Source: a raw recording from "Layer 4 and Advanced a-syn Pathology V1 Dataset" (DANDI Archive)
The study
Alpha-synuclein preformed fibrils, which seed Lewy-like aggregates, were injected into mouse primary visual cortex (V1). Neuronal calcium was then imaged in vivo to follow layer 4 activity 3-6 months later and, in another mouse line, activity at an advanced stage of pathology.

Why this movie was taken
It is one of many recordings in the collection, not chosen for what it shows. Live Scnn1a-Cre:GCaMP8s mouse 1420, V1, 3 months after injection; the file does not say whether it received fibrils or was a control. The run is labelled DG, read as drifting gratings; stimulus times are not stored. Two-photon imaging of GCaMP8s, mainly in layer 4 excitatory neurons: it brightens when they fire and does not label aggregates. Left: fluorescence. Right: same field, dF/F above each pixel's 30th percentile, black 0% to white +62%; fine speckle is noise, embossed edges are tissue motion. 150 frames, 0.4 s apart (four 10 Hz raw frames averaged), 0-59.6 s, excerpted from raw frames 202-801 of 1500. Rigidly aligned, smoothed, fixed contrast; bleaching not corrected. Scale not recorded; the picture may be rotated or mirrored.

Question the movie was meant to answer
Which cells, if any, change in brightness during the run, when, and are changes isolated or shared across the field?

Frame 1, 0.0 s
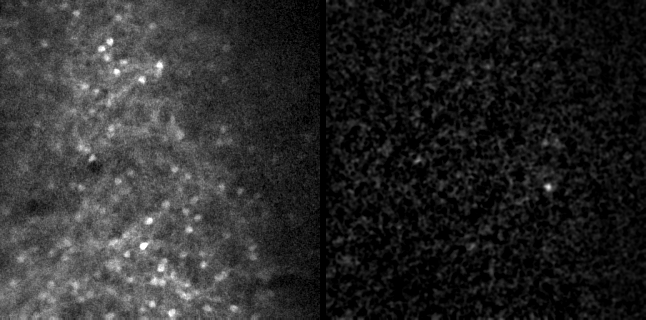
The layer 4 excitatory neurons of this mouse's visual cortex carry GCaMP8s, a calcium sensor that brightens when spikes open voltage-gated calcium channels. Layer 4 is the main cortical target of visual input from the thalamus and passes it on, largely to layer 2/3. In other work on mouse V1, drifting gratings drive sparse subsets of neurons tuned to orientation and direction, while running and arousal can shift many cells together. The run can therefore show whether cells fire alone or in shared volleys. Fibril-seeded alpha-synuclein, which accumulates at presynaptic terminals and in cell bodies, might alter that balance, but this animal's treatment is unknown and no aggregates are labelled.

At this moment the population is mostly quiet. Many small cell bodies sit in hazy neuropil, yet few rise above their own baseline: one neuron near the margin of the labelled region is clearly active, and a cell beside a dark gap, probably a vessel, is weakly raised. Several of the brightest somata show little dF/F, so their brightness probably reflects high expression or resting calcium rather than a current burst. The dim flank probably has weak expression, poor optical access or a different depth, so its silence says little about firing.

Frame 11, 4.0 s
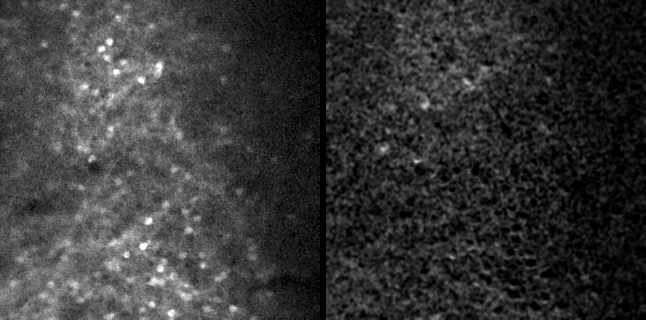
The layer 4 network goes from a lull to a growing, shared rise with a few cells firing on top. The margin neuron's transient is almost gone by 0.8 s, and the field stays below baseline until about 2 s. From 2.4 s the neuropil, a mix of dendrites and axons, brightens diffusely, first and most in the upper labelled region (about +10% at 2.8 s against +4% in the lower part), and the lower part follows by 4.0 s. One of the brightest somata in the lower group rises sharply at 2.8 s, holds through 3.2 s, then weakens and is back near its surroundings by 4.0 s, as expected of a brief burst; so a high resting signal does not mean a silent cell. A cell near the top peaks at 2.8 s and another on the dim flank at 3.2-3.6 s, so partners change rather than fire together.

The regional onset suits common visual drive or arousal better than a change of imaging plane, because bright resting somata keep their contrast. Slight sideways jitter embosses several edges by 4.0 s. The signal beside the vessel reappears as such an edge, so its earlier rise may also have been motion.

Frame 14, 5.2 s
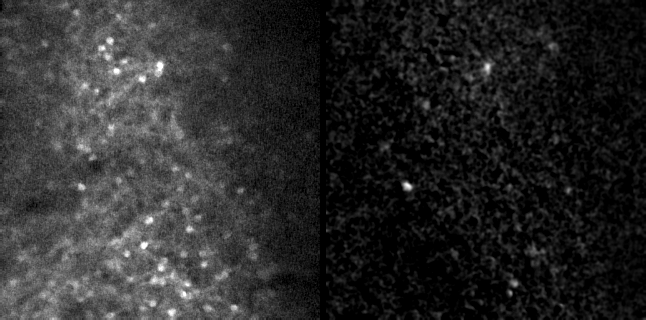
A few layer 4 neurons now fire strongly as the shared rise peaks and then collapses, so individual spiking separates from the population-wide signal. A neuron just beyond the vessel-like gap jumps from baseline at 4.0 s to the top of the dF/F scale by 4.4 s and is still clearly raised at 5.2 s. GCaMP8s rises quickly and decays more slowly, so this is probably a burst, perhaps with continued spiking. A second cell in the upper region, already raised at 4.0 s, is strong at 4.4 and 4.8 s and mostly decayed by 5.2 s. One bright soma of the upper group builds later, clearest at 4.8 s, as does a close pair in the lower group, so the cells overlap with staggered onsets.

The neuropil peaks at 4.4 s (about +16% in the upper region, +11% in the lower) and is nearly back to baseline by 5.2 s, probably as common input or arousal fades. Slight sideways jitter roughens the texture at 4.8-5.2 s, but few somata lose contrast, so a focus shift is not needed to explain the fall. The vessel-edge signal vanishes at 4.4 s, when the jitter pauses, favouring motion there.

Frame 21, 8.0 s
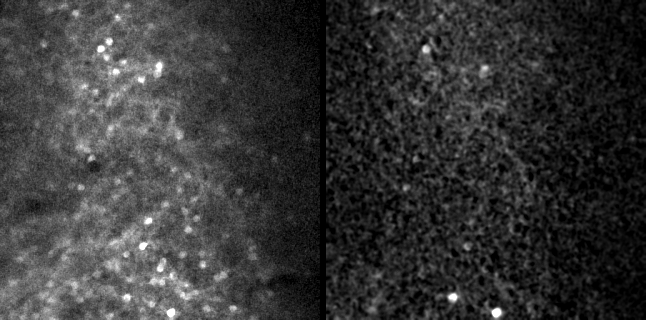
The layer 4 activity passes from one small set of neurons to another, while the shared signal recovers underneath. The neuron beyond the vessel-like gap stops its strong firing: its signal weakens at 5.6 and 6.0 s and is near baseline by 7.2 s, a decline that reflects calcium clearance and sensor unbinding as well as fewer spikes. A dim-flank cell near the top holds a moderate signal from 5.6 to 6.8 s and fades by 7.2-7.6 s. The bright upper soma flares near the top of the scale at 6.8 s and declines through 8.0 s, probably a fresh burst on top of its earlier activity.

By 7.6 s, two neurons at the lower edge have jumped to strong dF/F, one from a weak signal and the other from baseline, and both are very bright at 8.0 s. A distant upper soma rises with them. Their near-synchrony suggests shared drive, perhaps visual, but one coincidence cannot show it. The neuropil climbs back from 6.0 s to about +13% in the upper region at 8.0 s, close to its previous peak; the streaky texture at 6.0-6.4 s is probably sideways motion rather than dendritic activity.

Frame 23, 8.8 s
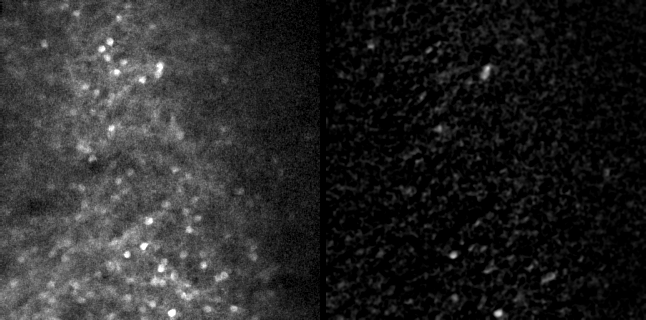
The layer 4 volley breaks up as its members decay at different rates, while other neurons take over singly. Of the two lower-edge cells that rose together, one falls clearly by 8.4 s and is weak by 8.8 s, whereas the other stays strong at 8.4 s and is still raised at 8.8 s, so it probably fired longer. The distant upper soma that rose with them fades to near baseline. The brighter upper-group signal persists through 8.8 s and resolves into two touching lobes, probably neighbouring neurons.

A cell in the middle of the labelled region appears at 8.4 s and is weaker but visible at 8.8 s, and one in the lower group, faint at 8.4 s, is clear by 8.8 s.

The neuropil falls from about +13% to baseline within 0.8 s across the field, consistent with fading common drive. The streaks at 8.8 s reflect slight sideways motion, but the resting somata keep their contrast, so a change of focus does not account for the drop.

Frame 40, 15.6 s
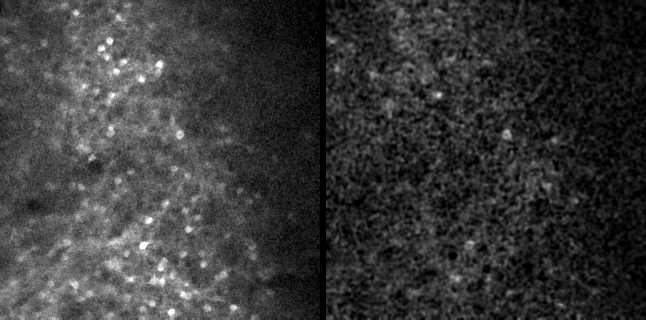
The layer 4 network falls into a lull of several seconds, then a shared rise appears by 15.6 s. The two-lobed upper signal and the middle and lower-group transients are gone by 10.0 s, and the neuropil sinks well below its usual level, lowest at 13.6-14.0 s. Spiking is probably sparse rather than absent: the persistent lower-edge neuron is weakly raised on and off, and another lower-edge cell shows a modest transient at 13.2 s that is gone by 14.4 s.

From 15.2 s the neuropil brightens across the field, reaching about +13% in the upper region at 15.6 s, and an upper-region neuron and one on the dim-flank border stand out. The border cell is ring-like, as expected when GCaMP fills the cytoplasm but not the nucleus. Common visual drive or an arousal change, perhaps with running, could recruit dendrites and axons this broadly; in other work on mouse V1, neuropil fluctuations are coherent over at least 200 micrometres (PMC5519560). Somata that stay quiet look dark only against their raised surroundings. The tissue is steady and resting somata keep their contrast, so the activation of the two cells is probably real.

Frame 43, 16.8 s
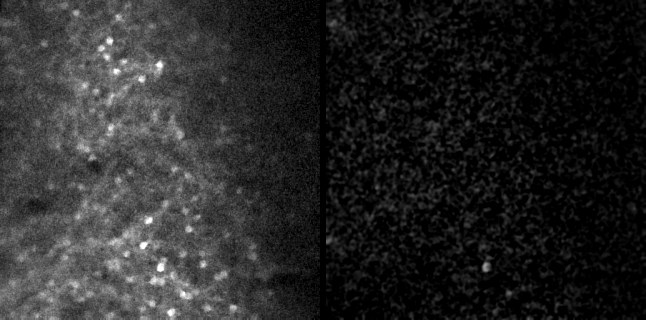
The layer 4 network drops out of its shared rise, and one neuron then becomes active on its own. The neuropil is still raised at 16.0 s, has more than halved by 16.4 s and is near baseline at 16.8 s. Fading visual drive or arousal could do this, as GCaMP8s can decay within a few hundred milliseconds. The fall also reaches the dim flank, whose weak haze rises and falls with the rest of the neuropil, and the imaging plane stays steady, so the loss need not be optical. The border cell is still raised at 16.0 s and fades by 16.4-16.8 s with the population, as a brief response to shared drive would; the upper-region neuron fades too.

By 16.8 s a lower-group soma, weak at 16.4 s, rises clearly. Its neighbours stay near baseline, so a brief spike burst is likely. The firing looks isolated, not part of a volley.

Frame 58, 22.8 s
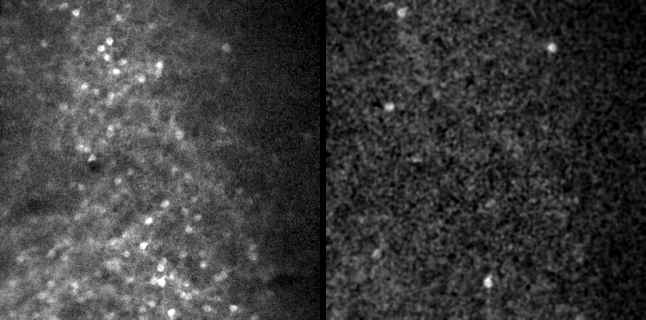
The layer 4 network stays mostly quiet for about five seconds, then several neurons and the neuropil brighten together by 22.8 s. The isolated lower-group soma weakens from 17.2 s and is nearly at baseline by 18.0 s, which supports a brief burst. Two mild neuropil rises follow: one at 18.0 s, about +9% in the upper region but little in the lower, and a broader one at 20.0 s. Just after the second, a mid-region neuron, the one that appeared at 8.4 s, fires alone at 20.4 s.

At 22.8 s the neuropil rises by 12-14% everywhere, and a top-edge cell, a dim-flank cell, an upper-region cell and a different lower-group soma stand out, all near baseline at 21.6 s. Common visual drive or arousal could recruit such scattered neurons. The soma active at 16.8 s stays silent while its neighbour fires, so the selection of cells changes between episodes. Resting somata keep their contrast, which argues against a focus shift as the main cause; this is a good candidate for a small volley.

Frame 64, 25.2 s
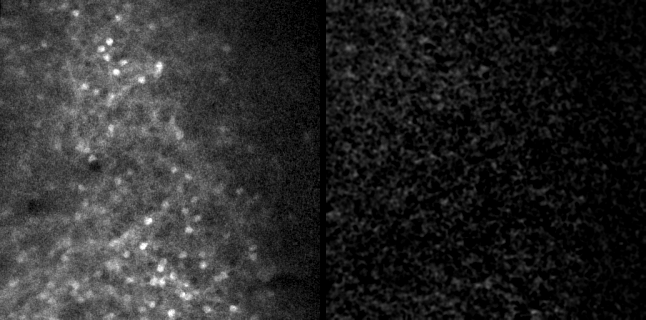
The layer 4 neurons that lit up at 22.8 s fade one by one, as expected if they spiked rather than merely came into focus. The lower-group soma stays strong at 23.2 s and declines stepwise, with only a trace left by 24.4-24.8 s. The dim-flank cell weakens from 23.2 s and is near baseline by 24.0 s, whereas the upper-region cell holds through 23.6 s and fades after 24.0 s. The different decays support a small volley, with longer firing or a larger burst probable in the lower-group and upper-region cells. The top-edge cell drops quickly by 23.2 s, so its response remains less certain.

The neuropil outlasts most of these cells. It stays at 12-14% through 23.6 s, dips at 24.0 s and surges again at 24.4 s, mainly in the upper region (about +16%), when cells near the vessel-like gap and in the upper region appear modestly; renewed shared input could do this. By 25.2 s the field is back near baseline. The dim flank follows throughout, as it does in every rise and lull, so its darkening does not by itself point to focus.

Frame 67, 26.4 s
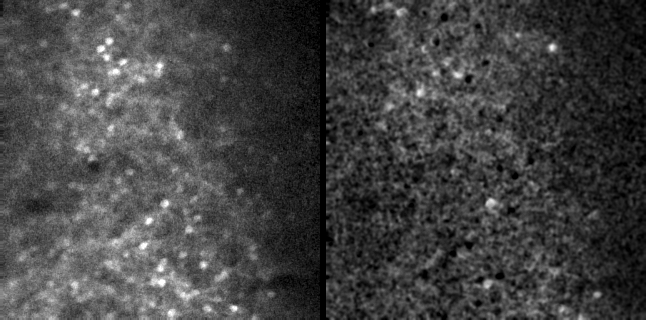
The layer 4 population leaves its lull for another broad rise, but a change of imaging plane soon makes individual cells unreliable as a measure of firing. The field is near baseline at 25.6 s. The neuropil brightens by about 11% in the upper region at 26.0 s, while the somata still look normal, and by 15-19% across the field, including the dim flank, at 26.4 s. The rise therefore starts before the displacement, so common visual drive or arousal probably contributes. At 26.4 s, however, many somata fall below baseline as sharp dark spots and fade in the raw fluorescence; about a tenth of the bright ones lose over a third of their contrast. Loss of firing would not remove cells that abruptly, so a focus shift is likely.

The best spiking candidate is a dim-flank neuron near the top, already raised at 26.0 s and much brighter at 26.4 s. A mid-field soma also jumps at 26.4 s, but only with the shift, so a burst is less certain. One upper-region signal sits directly beside a darkened soma, favouring displacement.

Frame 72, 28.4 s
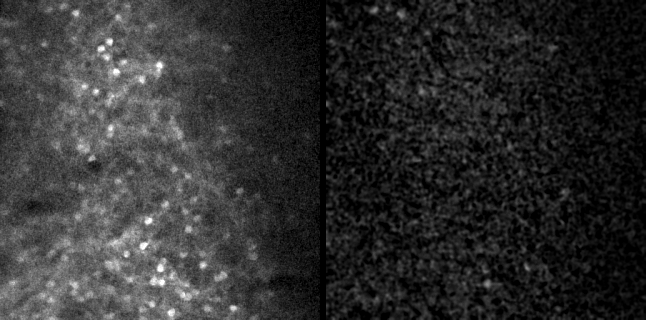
The layer 4 network slowly loses its shared rise after the shift in imaging plane resolves, and a few neurons fire through it. The displacement peaks at 26.8 s: more somata drop out as dark spots, several upper- and lower-group cells flare beside them, and the vessel-edge signal returns. The dark spots vanish by 27.2 s. The mid-field soma falls to a faint trace with them, so refocusing probably explains much of its flare.

Signals that outlast the shift are better evidence of firing. A top-edge cell is strongest at 27.2 s and declines through 28.4 s; an upper-region soma and a lower-group soma, both saturated at 26.8 s, stay raised at 27.2-27.6 s; and the dim-flank neuron near the top stays modestly raised through 28.0 s. The clearest burst comes from a neuron at the dim-flank border, which jumps from baseline at 27.2 s to strong dF/F at 27.6 s, then falls sharply by 28.0 s, with no matching jump in its neighbours.

The neuropil stays about 10-13% above baseline through 28.0 s, after focus has returned, and is only part-way down at 28.4 s. Much of the broad rise therefore probably reflects shared input.

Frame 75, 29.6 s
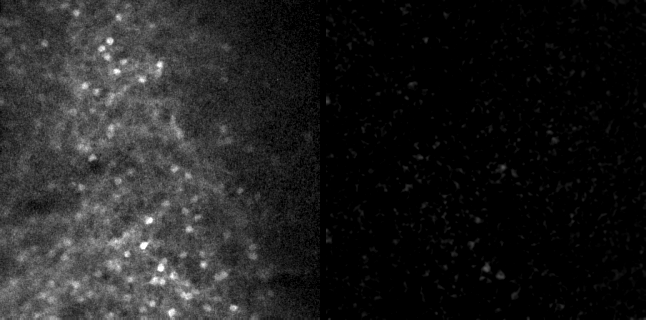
The layer 4 network sinks into a deeper lull while a small cluster in the lower group becomes active against it. One of that group's brightest somata, the one that fired alone at 16.8 s, rises sharply at 28.8 s, before the neuropil falls. It then weakens but stays raised through 29.6 s, as expected of a brief burst followed by calcium clearance. An adjacent soma keeps a modest signal at 29.2 and 29.6 s, perhaps through shared local input.

The neuropil stays weakly raised through 28.8 s, then drops by about 10% across the field at 29.2 s and stays low. Fading visual drive or arousal could explain this. The dim flank darkens too, but its haze follows the neuropil throughout, and resting somata keep their contrast, so a focus shift is not evident. A close pair beside the active somata loses brightness because one of its cells, active since 26.4 s, is ending its transient. A faint mid-field signal at 29.6 s is too weak to call a burst.

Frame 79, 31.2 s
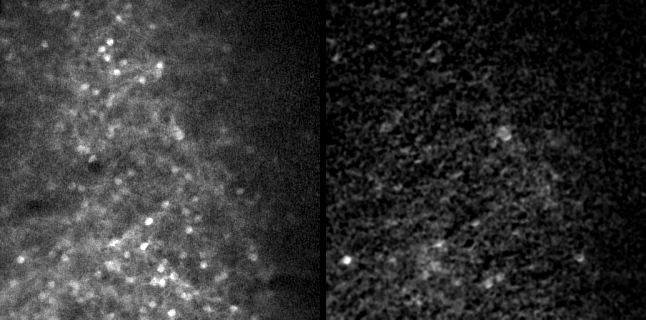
The layer 4 network stays in its lull for about another second, then a broad rise and one strongly firing neuron appear together at 31.2 s. The lower-group pair fades by 30.0 s, supporting a brief event. One of the brightest lower-group somata and a lower-edge cell rise modestly at 30.4 s and are near baseline by 30.8 s, perhaps after a few spikes each.

At 31.2 s a neuron well apart from the lower group jumps from baseline to near the top of the dF/F scale and becomes newly conspicuous in raw fluorescence, probably a burst. The ring-like neuron on the dim-flank border, faint at 30.4 s, brightens with the shared rise.

The neuropil rises by about 15% within 0.4 s in the lower labelled region, reaching +11% there against +4% in the upper region. This reverses the upper bias of several earlier rises, which a uniform optical change could not do; common visual drive or arousal recruiting a different part of the network is a reasonable guess. Streaks point to slight sideways motion, but resting somata keep their contrast, so the lower-group patch probably reflects local neuropil activity rather than refocusing.

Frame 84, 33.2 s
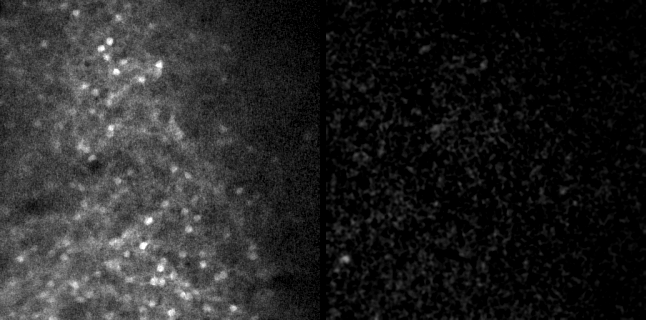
The layer 4 network loses its shared rise by 32.4 s, while two separate neurons fire on different schedules. The neuron apart from the lower group stays near the top of the dF/F scale through 32.0 s, then declines to a modest signal at 33.2 s. It fades more slowly than its surroundings, which supports real spiking, probably a sustained or repeated burst followed by calcium clearance. The dim-flank border neuron that fired at 27.6 s does so again: it jumps from baseline at 31.6 s to strong dF/F at 32.0 s, weakens at 32.4 s and is almost gone by 32.8 s, as expected of a shorter burst.

The lower-group patch fades step by step, with the lower-region neuropil falling from about +11% at 31.2 s to +3% at 32.4 s, as waning local input could do. The upper-border signal also declines gradually, through 32.0 s. The neuropil rebounds mildly at 32.8 s but is back near baseline by 33.2 s, with no clear group of somata recruited; weak shared input or an optical fluctuation could do this.

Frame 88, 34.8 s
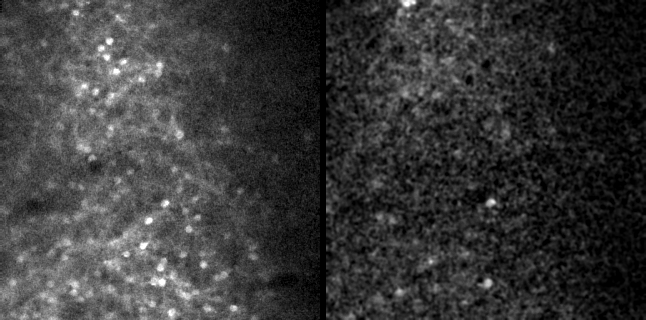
The layer 4 network passes through a near-silent moment, then builds a shared rise over about a second, with a few neurons firing on top. At 33.6 s the last trace of the neuron apart from the lower group is fading and the neuropil is below baseline. The neuropil then brightens progressively from 34.0 to 34.8 s, most in the upper labelled region (about +15%). This gradual, uneven build suits dendrites and axons recruited by visual drive or arousal better than a sudden displacement.

A top-edge neuron is bright at 34.4 s and near the top of the dF/F scale at 34.8 s. A soma just above the lower group and another within it, the one that fired at 22.8 s, are faint at 34.4 s and strong by 34.8 s, so onsets are staggered and bursts are likely. The first sits where the mid-field soma flared at 26.4 s, so that earlier flare may have included real firing after all. Two upper-group somata drop below their surroundings, but few other cells lose contrast, so any focus shift is small; whether the new signals persist should help separate the two.

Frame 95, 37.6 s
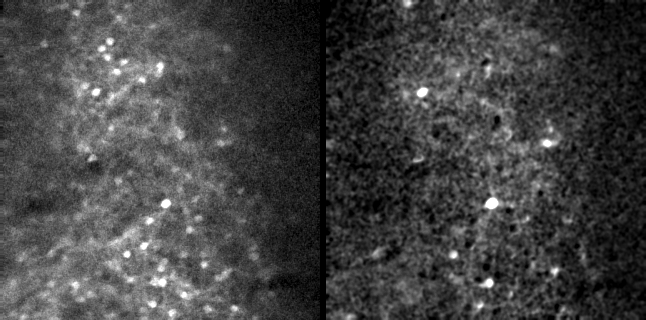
The layer 4 network carries its shared rise through two overlapping rounds of firing, with several neurons active in both. The top-edge cell and lower-group soma stay at or near the top of the scale through 36.0 s, so spiking is likely. The soma just above the lower group peaks with them at 35.2-35.6 s, several upper-region neurons join briefly, and a second lower-group cell fires by 36.0 s. By 36.8 s these signals have weakened but not vanished, and the neuropil has come down from about +18% to +11%, as waning visual drive or arousal could produce.

At 37.2 s the soma just above the lower group jumps back to the top of the scale while the neuropil is lower still. This is probably a fresh burst, and it stays saturated at 37.6 s; both lower-group cells also rise again.

At 37.6 s an upper-region soma that was active earlier flares, a dim-flank border cell jumps to strong dF/F and the neuropil rebounds to about +16%. A handful of somata turn dark between 35.2 and 37.6 s and the vessel-edge signal returns, so a small displacement probably adds to these late activations, though far less than at 26.8 s.

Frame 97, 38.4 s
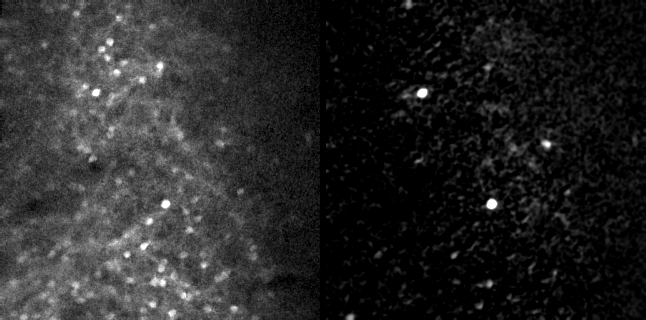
The layer 4 population loses its shared rise, leaving three scattered neurons active against an almost silent background. The upper-region soma and the soma just above the lower group stay at the top of the dF/F scale through 38.4 s, while the dim-flank border cell is saturated at 38.0 s and only slightly lower at 38.4 s. All three outlast the dark spots, which have largely resolved by 38.0 s, so the earlier doubt about the upper and border cells now tips toward real spiking. The two saturated cells probably fired large or repeated bursts, with calcium clearance adding to their persistence.

Of the lower-group signals, the long-active soma declines stepwise and remains faintly visible at 38.4 s, as a decaying burst would, whereas most of the others are gone, after a few spikes or through refocusing. A small neighbour of the upper soma brightens briefly at 38.0 s.

The neuropil falls from about +16% to baseline in 0.8 s, a little later on the dim flank. Waning visual drive or arousal could explain this; slight sideways jitter persists, but somata recover their contrast without any sign that refocusing drives the fall.

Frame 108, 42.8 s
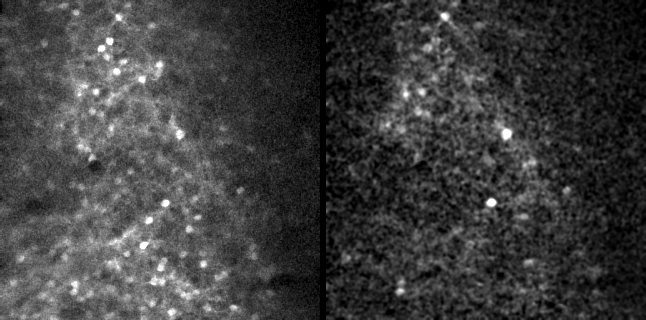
Two layer 4 neurons keep firing through a deep lull before a broader rise returns. The soma just above the lower group has stayed bright since 37.2 s and the upper-region soma since 37.6 s; the latter weakens at 41.2-41.6 s, recovers by 42.0 s and is still strong at 42.8 s. GCaMP8s usually decays much faster, so continued or repeated spiking explains this better than slow calcium clearance. Both dip at 41.2 s as the background falls by about 6%, so neuropil haze or an optical change may contribute.

The dim-flank border cell nearly fades by 40.0 s. At 40.4-40.8 s a soma above the vessel-like gap, the mid-region cell active at 20.4 s, and a lower-group soma fire briefly; the latter lasts longer, and both are almost gone by 42.0 s.

The neuropil then rises, most in the upper labelled region (about +16% at 42.8 s), while a top-edge cell and the ring-like border neuron seen at 15.6 s jump to strong dF/F at 42.8 s. Shared drive or arousal is plausible; resting somata and the vessel-like gap stay distinct, arguing against a large focus shift.

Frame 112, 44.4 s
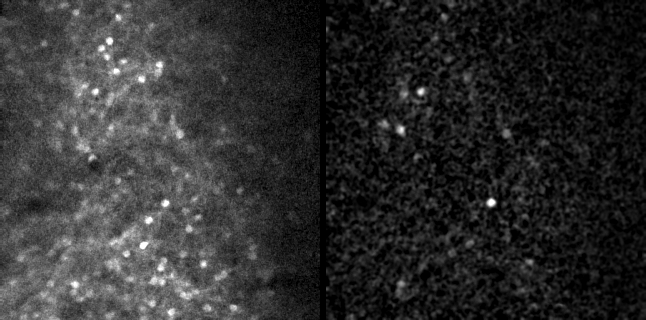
The layer 4 network's shared rise peaks as the broadest co-activation so far and then collapses, leaving a few neurons that outlast it. The neuropil reaches about +18% at 43.2-43.6 s, and some two dozen somata stand out above it, many more than in the preceding lull; it falls at 44.0 s and is down to about +5% across the field by 44.4 s. A cell above the vessel-like gap reaches the top of the scale at 43.2 s, while an adjacent upper-region pair, one of them active since 37.6 s, strengthens. The gap cell and that soma remain clear at 44.4 s, so spiking is likely and shared drive plausible. The ring-like border neuron declines stepwise from 43.2 s to a weak signal, as calcium clearance after a burst predicts, and the top-edge cell has mostly faded.

The soma just above the lower group stays very bright through the collapse, so its sustained firing does not simply follow the population.

A bright lower-group soma flares at 43.2 s and decays over the next 0.8 s, as a brief burst would; a cell near the lower margin stays strong through 44.0 s. Only a few dark spots appear, so displacement explains little of this volley.

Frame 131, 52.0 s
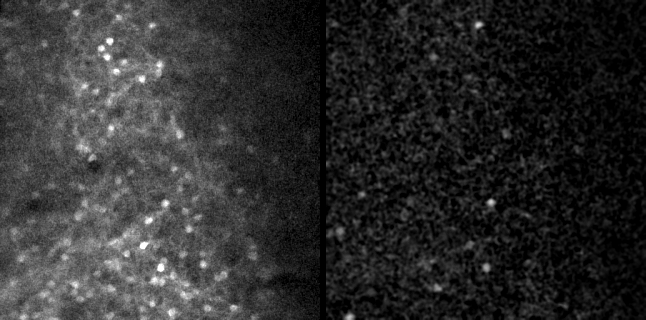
The layer 4 network cycles between deep lulls and broad rises, while some neurons are active in more than one cycle. The gap cell and upper pair are nearly gone by 45.6 s, as expected of ended bursts. The soma just above the lower group also falls then, from the top of the scale to about 20% dF/F, yet saturates again by 46.0 s. The whole field changes by less than a tenth over this time, so a real pause and renewed spiking are likelier than optical loss and recovery. Its weaker moments at 45.6 and 49.6 s match population lulls, so it may share part of the common drive; it remains moderately raised at 52.0 s.

At 47.6 s several cells flare together: a lower-edge neuron that has built up since 46.4 s, the ring-like border neuron and a dim-flank cell all reach strong dF/F, with the somata otherwise steady, so shared drive is plausible. The lower-edge neuron is faint by 49.6 s. The top-edge neuron that fired at 2.8 s saturates from 50.4 to 51.2 s and is fading by 52.0 s.

The neuropil sinks in the lull at 49.6 s, dim flank included, as it has in earlier lulls, without any loss of soma contrast.

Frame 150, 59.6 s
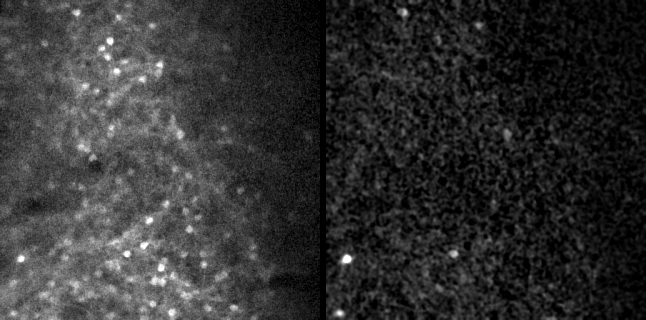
The layer 4 network cycles through two more lulls and rises, ending with a few strongly firing neurons. The soma just above the lower group is quiet at 53.2-54.4 s, so its long active episode has ended, but it fires briefly at 55.2 and again at 58.8 s, each time during a shared rise. The top-edge neuron reappears at 54.4 s against weak neuropil, probably a fresh burst.

Both rises, near 55.6 and 58.0-58.8 s, are strongest in the lower region (up to about +9%). The lower-group soma that fired at 22.8 and 35-36 s flares at 56.0 s and is gone by 57.2 s, when the whole field is dark, as fading common drive would predict. Streaks at 58.4 s suggest slight sideways motion, but a lower-corner cell that is strong from 58.4 s stays raised at 59.6 s, favouring spiking, and the ring-like border neuron is modestly active.

From 58.8 s the neuron apart from the lower group, last strongly active at 31.2-32.4 s, rises again and saturates at 59.2-59.6 s, a convincing second burst. Over the run, brief, staggered single-cell firing is combined with episodes that recruit many cells, above all at 42.8-43.6 s; without stimulus times or treatment, neither tuning nor pathology can be inferred.

